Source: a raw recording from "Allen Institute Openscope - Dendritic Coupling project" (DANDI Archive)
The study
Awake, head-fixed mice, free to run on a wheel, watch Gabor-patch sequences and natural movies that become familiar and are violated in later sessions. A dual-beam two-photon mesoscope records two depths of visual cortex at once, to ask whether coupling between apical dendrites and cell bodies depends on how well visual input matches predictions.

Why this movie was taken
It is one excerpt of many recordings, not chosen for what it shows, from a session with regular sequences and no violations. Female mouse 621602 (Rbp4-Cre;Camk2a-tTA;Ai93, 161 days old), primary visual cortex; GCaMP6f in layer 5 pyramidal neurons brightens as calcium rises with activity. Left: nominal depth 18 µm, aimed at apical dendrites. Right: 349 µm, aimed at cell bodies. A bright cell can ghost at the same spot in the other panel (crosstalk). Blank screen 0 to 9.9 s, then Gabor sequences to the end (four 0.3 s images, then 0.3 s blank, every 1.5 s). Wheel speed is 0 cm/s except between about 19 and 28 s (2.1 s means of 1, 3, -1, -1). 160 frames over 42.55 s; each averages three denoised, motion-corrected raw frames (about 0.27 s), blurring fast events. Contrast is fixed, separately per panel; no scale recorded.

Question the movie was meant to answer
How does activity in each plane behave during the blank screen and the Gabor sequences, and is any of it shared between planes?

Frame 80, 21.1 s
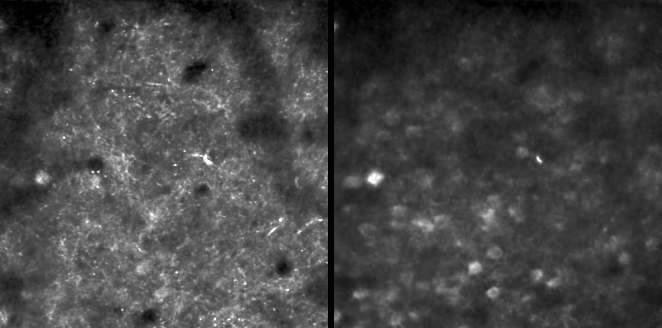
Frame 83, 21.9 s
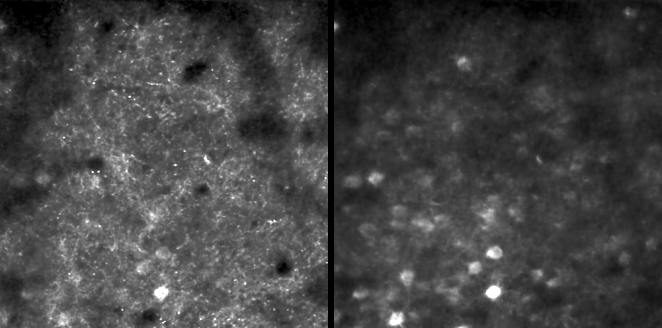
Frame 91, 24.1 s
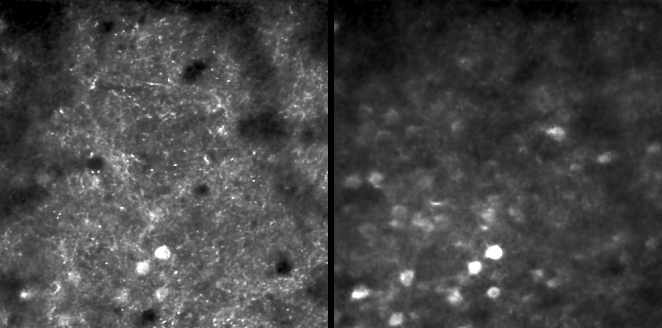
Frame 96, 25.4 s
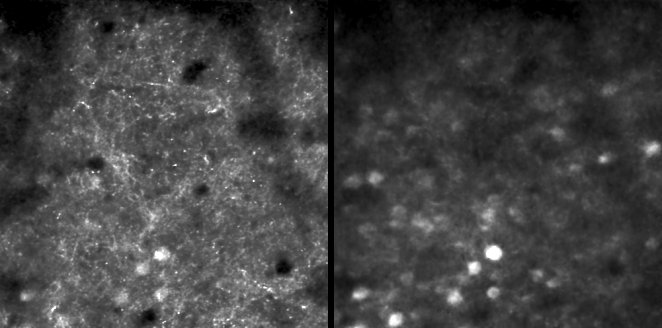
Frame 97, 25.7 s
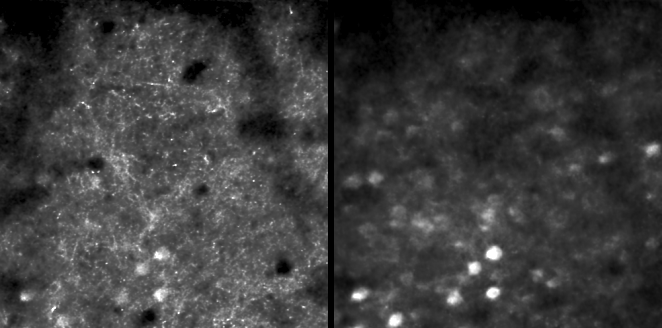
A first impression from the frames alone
Somatic activity is densest during the movement bout, yet strong multi-segment tuft ignitions fall mostly outside that dense period. Seen: from about 21.4 to 28 s several somata saturate in turn, but the tuft plane adds mainly ghosts and thin, scattered segments. The strong ignitions of thick or multiple segments come at 11.2, 20.6-21.1, 29.2, 32.1-32.7, 36.1 and 37.5 s, only the second of them within the bout, near its start. Inference: during arousal, somatic output may rise without matching tuft calcium, so coupling may depend on state. Alternatives are that the bursting cells' tufts lie outside the field, or that a small focus shift hid thin dendrites. The notes treat these events singly and do not draw the contrast. It is one bout only.

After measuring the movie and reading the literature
Dendrites and cell bodies peak together during movement
In one brief movement by one mouse, many cell bodies lit up and the dendrites near the brain surface, first thought to stay quiet, also had their busiest two seconds of the clip, mostly as many thin scattered branches rather than a few thick ones.

What cannot be tested comes first. There is one movement bout in one mouse; no other opened movie contains both running and stillness; no z-position or pupil trace is given; and tufts cannot be assigned to the imaged somata. State-dependent coupling can be neither shown nor ruled out here. What can be tested is whether the tuft plane stays quiet while somata burst.

It does not. The somatic half of the observation is right: active deep components rise from 5-7 to 13-17 per frame between 21.4 and 28 s, and many tuft-panel blobs are ghosts. But with ghosts removed, the tuft plane has its own maximum at 23.4 to 25.6 s: 65 segments per frame against 12 to 21 in still periods. Under a stricter filter, 9 of 38 large bright events fall in those 2.2 s, and 10 of 38 in the reader's window. The wide window is not significant (p=0.24); the narrow one is (p=0.025) but was chosen after looking, and the events form one dense episode, so this is a description of one burst, not a tested effect.

The reader was partly right. Twelve of 14 separate episodes fall outside the window, although it is only about a sixth of the clip, and at the strictest size and brightness the bout is not highest. The bout's segments are mostly thin and scattered.

Processing and focus were considered. Averaging three raw frames and denoising can merge fast events and dim brief ones, but act alike in and out of the bout. The excerpt contains a single bout by chance. Contrast clipping saturates somata, so deep signal is a lower bound. Lateral shift stayed within 0.2 px. An axial shift remains possible, because static correlation falls in both planes and tracks the tuft count. Against it, segments start over about four seconds, dimming is not increased, and vessel contrast is not lost.

Only the trailing flank, 25.5 to 27.7 s, has an unusually low tuft-to-deep ratio (0.06). Slow somatic decay or attenuation toward the tuft would suffice (inference). Tuft and deep activity co-vary with the bout left out (rho 0.37, shift p=0.009) and in four of five other movies, including still mice with bursts. Speed predicted nothing in the two running movies.

The record has no such analysis. Francioni et al. 2019 already reported that locomotion raises layer 5 activity without changing soma-tuft coupling. This clip leaves nothing firm to add.

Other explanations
1. State-dependent decoupling (first reader), about 7%. For: ratio 0.06 at 25.5-27.7 s, few thick ignitions in the bout. Against: tuft maximum inside the bout.
2. Trailing-flank dip is slow or saturated somatic decay, or attenuation of modest somatic events before the tuft (about 70% as account of the dip only). For: cross-correlation peaks with tuft one frame ahead of deep; published attenuation of about 40% of somatic events. Against: not tested on single cells.
3. Small axial shift brings new thin segments into the tuft plane, about 18% as main cause. For: static correlation falls in both planes and tracks segment count. Against: no matching dimming; onsets of 68 bout segments are spread over 21.2-25.0 s (10-90%), with median pairwise trace correlation 0.35, not one common step; vessel contrast not reduced; 34% of the sites also brighten to half their bout peak at other times. The other 66% did not, so that last point is weak.
4. Residual crosstalk from deep neurites, about 5%: kept segments have right < 0.5 x left and lie off the soma mask.
5. Spontaneous population burst coinciding with the wheel movement, about 30% (compatible with co-peaking): comparable relative bursts occur in 3 of 3 still movies.

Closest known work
Nearest: PMC6974354 (opened in passages), Francioni et al. 2019. Same: layer 5 V1 of awake mice, soma/tuft calcium, still versus running; locomotion raised activity without altering somato-dendritic coupling, and about 40% of somatic events attenuated before the tuft. Differs: sparse labelling, compartments of the same cell, mainly GCaMP6s, many bouts. Nothing firm is left as new; the clip agrees in direction. It reports the same null on locomotion from Beaulieu-Laroche et al. 2019 (not opened).
PMC10860604 (opened in passages): same programme, tufts and somata in separate planes, no locomotion coupling test in the passages read.
PMC11281783 (abstract only): locomotion-state cholinergic input enhances layer 5 responses.
PMC13537764 (abstract only): tuft and soma encoding differ in frontal cortex.

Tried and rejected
Z-score masks with a dynamic ghost mask and absolute thresholds with dynamic and static masks were replaced by amplitude-ratio filters, because the dynamic mask deletes tuft segments that bleed into the deep panel and the a check static mask lets some ghosts through. At low and middle thresholds all agree on a tuft peak at 23.4-25.6 s; at the highest brightness and size the bout is not highest. Lateral motion rejected. Axial motion tested indirectly and not excluded. Scan test: p=0.013 with independent segments, no information with episodes intact. Speed versus activity in two running movies: no relation. Tests needed but impossible here: several bouts, z-position trace, pupil, single-cell soma-tuft matching. The display clip saturates somata, so deep mass in the bout is a lower bound.

